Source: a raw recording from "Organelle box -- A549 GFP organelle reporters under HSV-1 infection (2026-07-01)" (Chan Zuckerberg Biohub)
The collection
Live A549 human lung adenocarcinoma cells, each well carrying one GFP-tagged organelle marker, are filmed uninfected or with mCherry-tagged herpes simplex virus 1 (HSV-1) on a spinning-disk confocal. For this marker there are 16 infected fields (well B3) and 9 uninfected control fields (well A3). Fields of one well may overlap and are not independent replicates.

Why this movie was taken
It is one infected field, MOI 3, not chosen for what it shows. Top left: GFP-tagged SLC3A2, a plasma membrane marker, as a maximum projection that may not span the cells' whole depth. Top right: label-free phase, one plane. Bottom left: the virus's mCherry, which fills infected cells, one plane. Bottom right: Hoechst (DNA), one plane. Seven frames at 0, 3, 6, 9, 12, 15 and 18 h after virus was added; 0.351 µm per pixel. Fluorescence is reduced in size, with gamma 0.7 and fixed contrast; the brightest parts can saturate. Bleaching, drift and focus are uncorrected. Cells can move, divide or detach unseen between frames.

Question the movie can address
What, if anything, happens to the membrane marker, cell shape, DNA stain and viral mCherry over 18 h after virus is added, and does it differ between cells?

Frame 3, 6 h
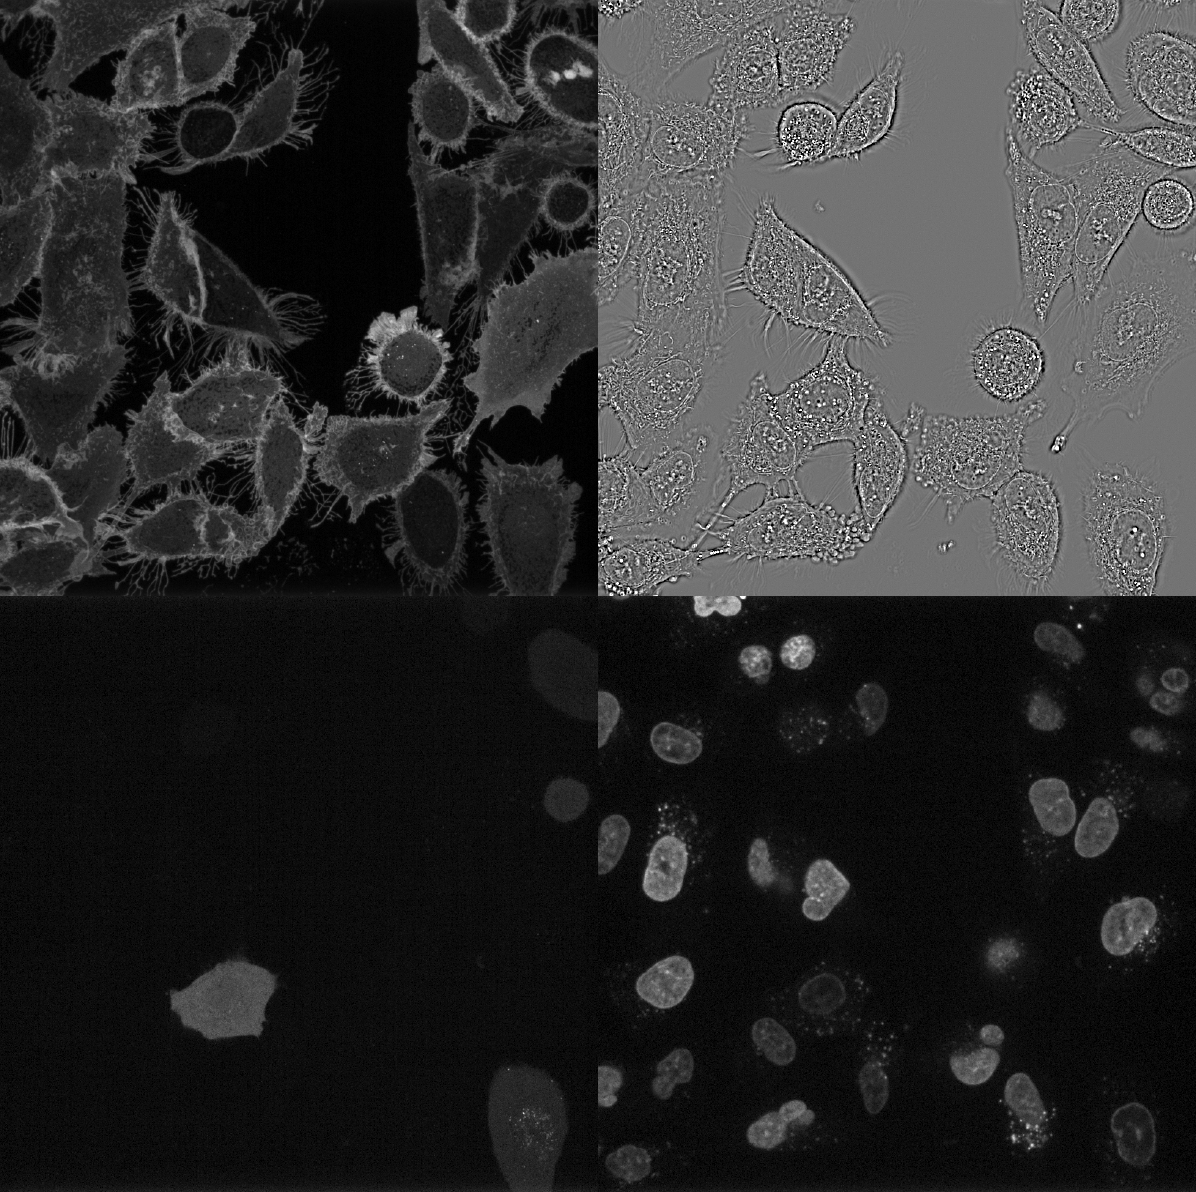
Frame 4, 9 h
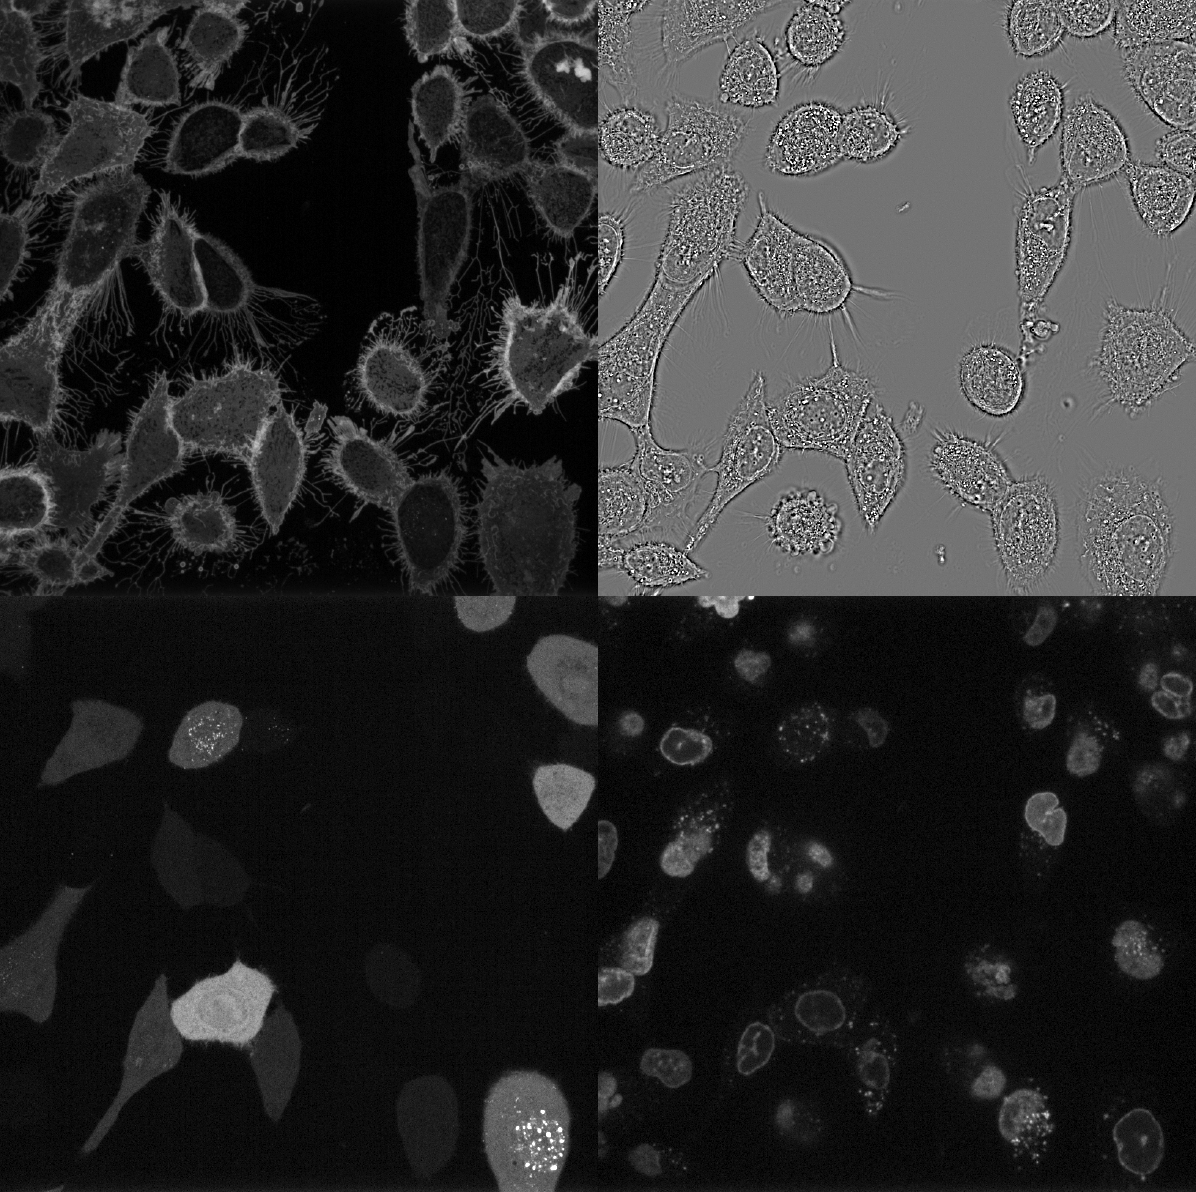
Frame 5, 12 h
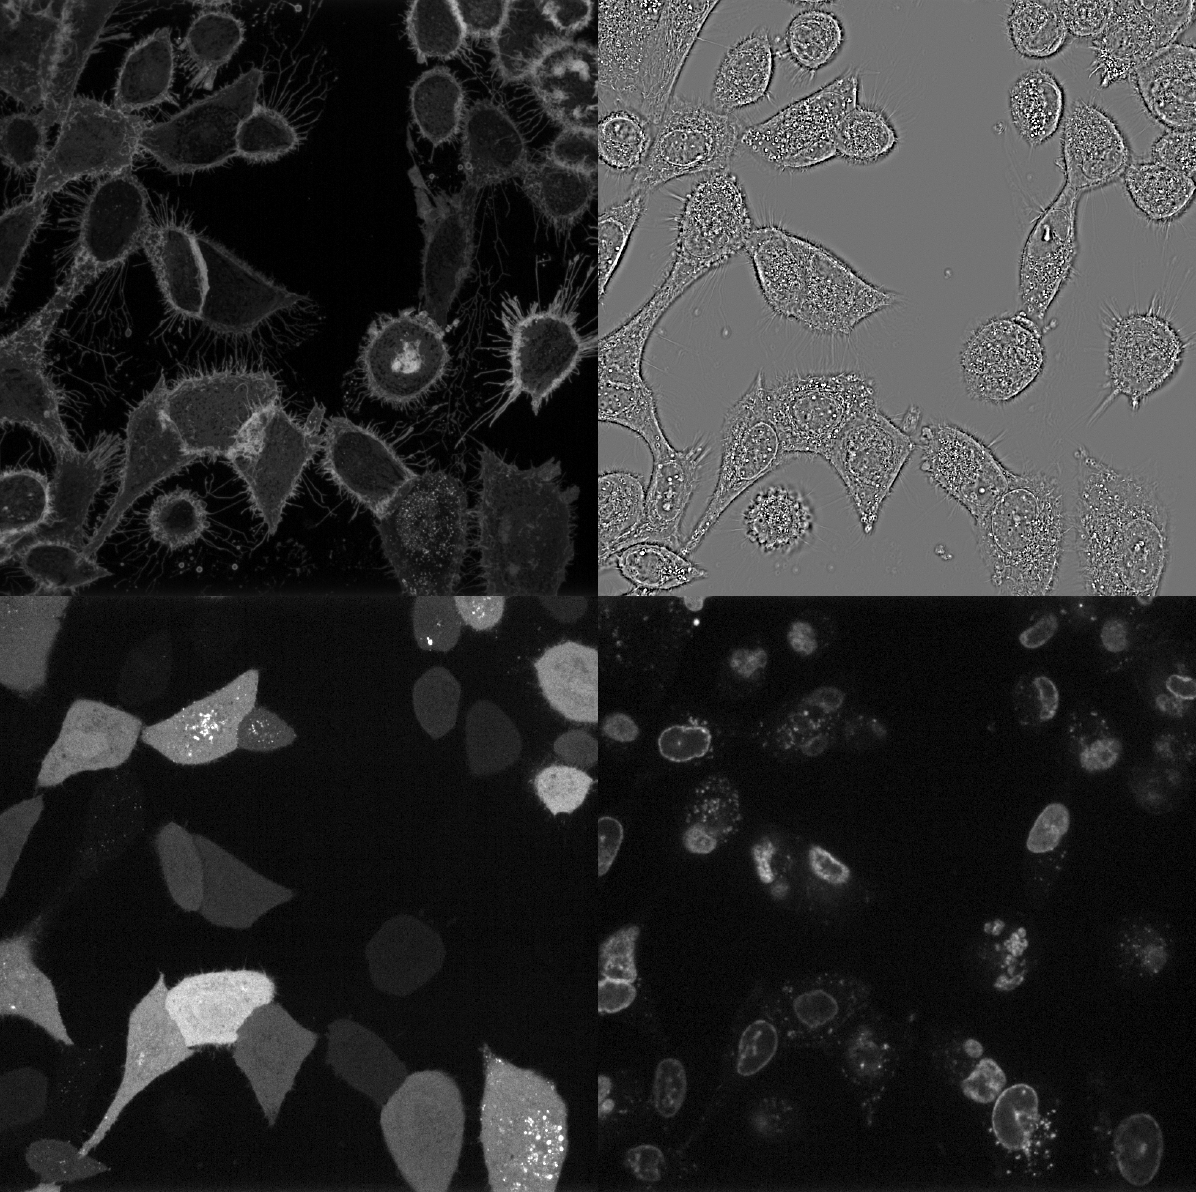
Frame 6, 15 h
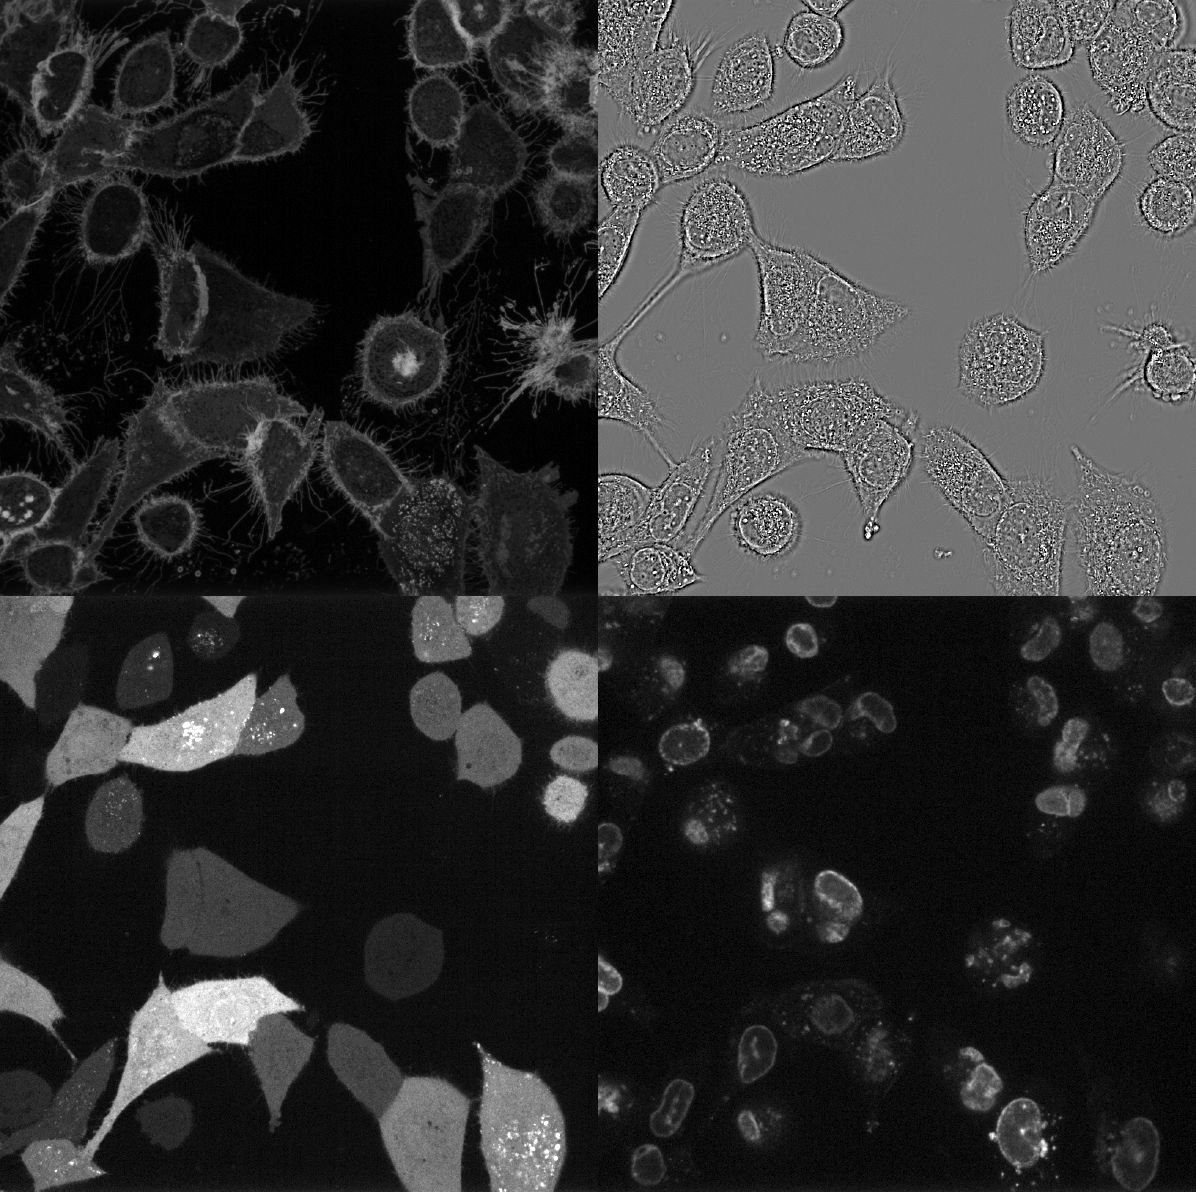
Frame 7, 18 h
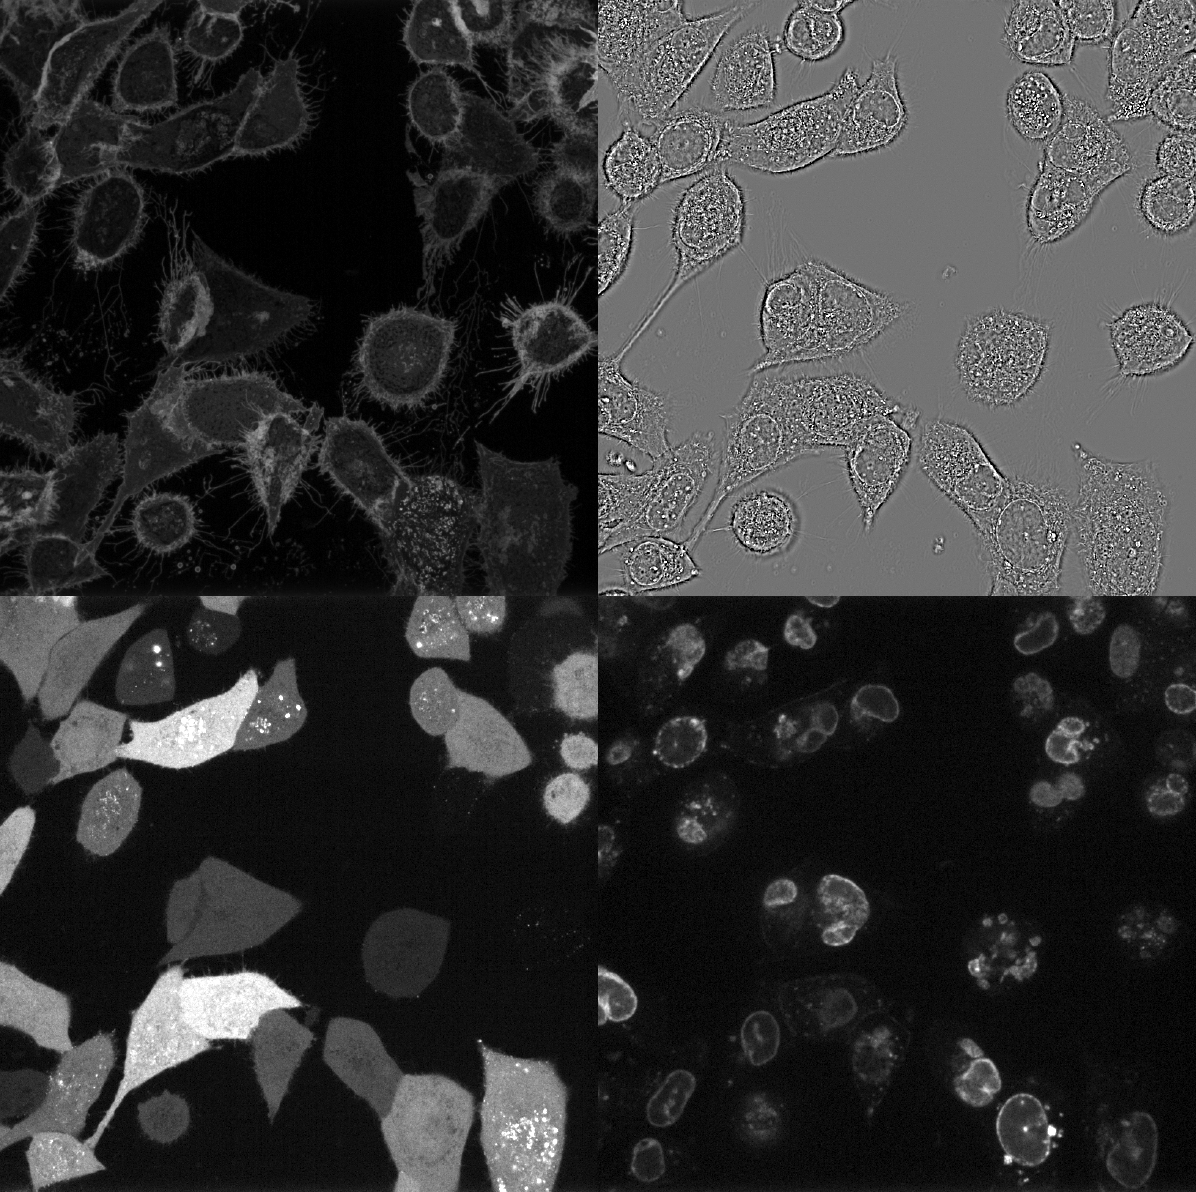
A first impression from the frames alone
A touching pair equalizes its viral mCherry while part of the boundary stays marked. Frames: the partners differ visibly at 12 h (about 1.5-fold in the earlier notes). At 15 h and 18 h they match across an incomplete dark seam whose course changes, and SLC3A2 still marks the contact. Other touching expressers, such as the strongest expresser and its neighbours, keep sharp differences. Established: HSV-1 glycoproteins can fuse cells, and free mCherry diffuses through a cytoplasmic opening. Inference: a partial or late fusion pore let the cytoplasm mix before the membranes cleared. Equal synthesis or overlapping thin cells could mimic it.

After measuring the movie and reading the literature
Two touching infected cells reach matching viral glow
In one pair of neighbouring herpes-infected cells, a 1.5-fold difference in viral glow at 12 hours is almost gone at 15 and 18 hours while a membrane line remains between them; whether anything passed between the cells was not tested, and one cell levelling off while the other catches up would be enough to explain it.

The test that would show exchange between these cells, bleaching one and watching the other, cannot be run on this archive. The match is seen; its cause is untested, and it concerns one pair.

As HSV-1 infection proceeds, each cell fills with viral mCherry at its own pace. Just below the cell-free gap, two touching cells start unequal and end equal. The left/right ratio is 1.61 at 9 h, 1.49 at 12 h, 1.04 at 15 h and 0.97 at 18 h; separate disc measurements agree. Levels are mid-range, so saturation and display gamma are not responsible. SLC3A2 is a maximum projection and mCherry a single slice, so a tilted interface could make the seam look incomplete at 15 h, but not equalise the two interiors.

The boundary does not progressively clear. At 15 h a faint dark seam occupies the upper contact. At 18 h it is deeper and nearly continuous, a dip of 0.27 against 0.06 in control tracks, and SLC3A2 rings the shrinking left cell. A tiny pore out of plane would leave no such mark.

Independent accumulation is the more likely cause, about 70%. From 12 to 15 h the left cell grew x1.15 and the right x1.65. Among 23 other cells of similar brightness, 4 grew as little as the left and 10 as little as the right. Differences narrow equally often with or without contact: 16 of 23 unequal touching pairs and 157 of 241 non-touching pairs. Some pairs touch equality and part again.

Some measurements go against this. No other initially unequal pair, 0 of 264, matched within 6% at both late times, although this pair was chosen because it matched. The left cell's slowing is near the low end, as loss to its partner would also give. Its in-plane integral falls from 15 to 18 h, as its section shrinks. Loose matching is somewhat commoner in touching pairs: 4 of 33 against 12 of 286, p=0.07 with this pair included, and 2 of 23 against 7 of 241 without it among initially unequal pairs. Pairs share cells and all fields share one well. I therefore keep a small pore at about 20%.

The archive has no paper. Pseudorabies virus opens gB-dependent pores between infected neurons before syncytia form (PMC2763221). Fusion is described as rare in HSV-1 infection (PMC5962101). Onset of viral mCherry is known to vary by more than 3 h between cells (PMC5671993), which makes the catch-up reading ordinary. Only an HSV-1 epithelial pore would be new, and it is not shown.

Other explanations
1. Small or late fusion pore, about 20% (judgement).
For: a close match at two frames; flat level inside each cell; free mCherry would be expected to equilibrate through a pore well within 3 h (inference); weak seam at 15 h. Loose matching (within 15% at both times) is somewhat commoner in touching pairs: 4 of 33 including this pair against 12 of 286 (p=0.07). Leaving this pair out and counting only pairs unequal at 12 h, it is 2 of 23 against 7 of 241. Pairs share cells, so this is only suggestive; sister cells or shared local timing could do the same (inference).
Against: no boundary clearing; seam clearer at 18 h; no clear donor loss; no contact effect on narrowing (16/23 against 157/241). A small pore outside the imaged plane is not excluded by any of these.
2. Other causes, about 10%, mainly overlapping thin margins or a tilted interface in the single mCherry plane. This can produce an incomplete seam at 15 h, but not equal levels tens of pixels away on both sides. Thickness differences could shift the ratio by a few per cent.
3. Saturation, gamma, drift or bleaching: not the cause. Levels are mid-range, channels register, and global effects do not alter a within-frame ratio.
4. Complete fusion: not supported; SLC3A2 and the seam persist and nuclei stay on their own sides. SLC3A2 interior ratios were too ROI-dependent to test membrane mixing.

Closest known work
Nearest for the pore reading: PMC2763221 (opened by passages). Pseudorabies virus forms gB-dependent pores between infected neurons, passing small dye first and dextrans by about 24 h, with syncytia later. Same: alphaherpesvirus, content mixing before full fusion. Differs: virus, neurons, direct dye and electrical tests. What would be left as new is only the HSV-1/epithelial-cell case, and that is untested here.
Nearest for the catch-up reading: PMC5671993 (opened by passages). With an mCherry HSV-1, fluorescence onset differs by more than 3 h between cells. Differs: Vero cells, first 10 h, no neighbour pairs. Little is left as new.
PMC4431828 (opened by passages): VZV-infected, and also HSV-1-infected, cells transfer fluorescent proteins in bulk to axons; cell-to-axon, with cycloheximide and FRAP controls for VZV.
PMC5962101 (opened by passages): cell fusion rarely occurs in HSV-1 infections, though mutants or salubrinal cause it. The strain here is unstated.
PMC6570482 (opened by passages): cell-to-cell variation in timing and rate of HSV-1 gene expression.
PMC10892784 (abstract only): gB of a hyperfusogenic strain enhances cell-cell fusion.

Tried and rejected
- Photobleaching, mCherry z-stacks, finer time steps: needed, cannot be run on this archive.
- Ratios for 33 touching pairs, coincidence baseline over 318 other same-field pairs, then a split by contact (29 touching and 289 others; 3 of the 33 touching pairs were not in that table and the target was left out). In a check, 1 of 318 matched within 6% at both times; it (B-N, B_3_0) was already only 1.15-fold apart at 12 h.
- Area and integral balance: single plane and continuing synthesis prevent a conservation test.
- SLC3A2 interior ratio as a membrane-mixing test: ROI-dependent, dropped.
- Seam depth at 15 h in a check: faulty null, redone in a check.
- Uninfected control: no mCherry, so it cannot test equalisation.
- No confirmed fusion event was available as a positive control, so failing to see a pore carries little weight.
- Cells and contacts were picked by eye; the brightest cells saturate, which compresses some ratios.

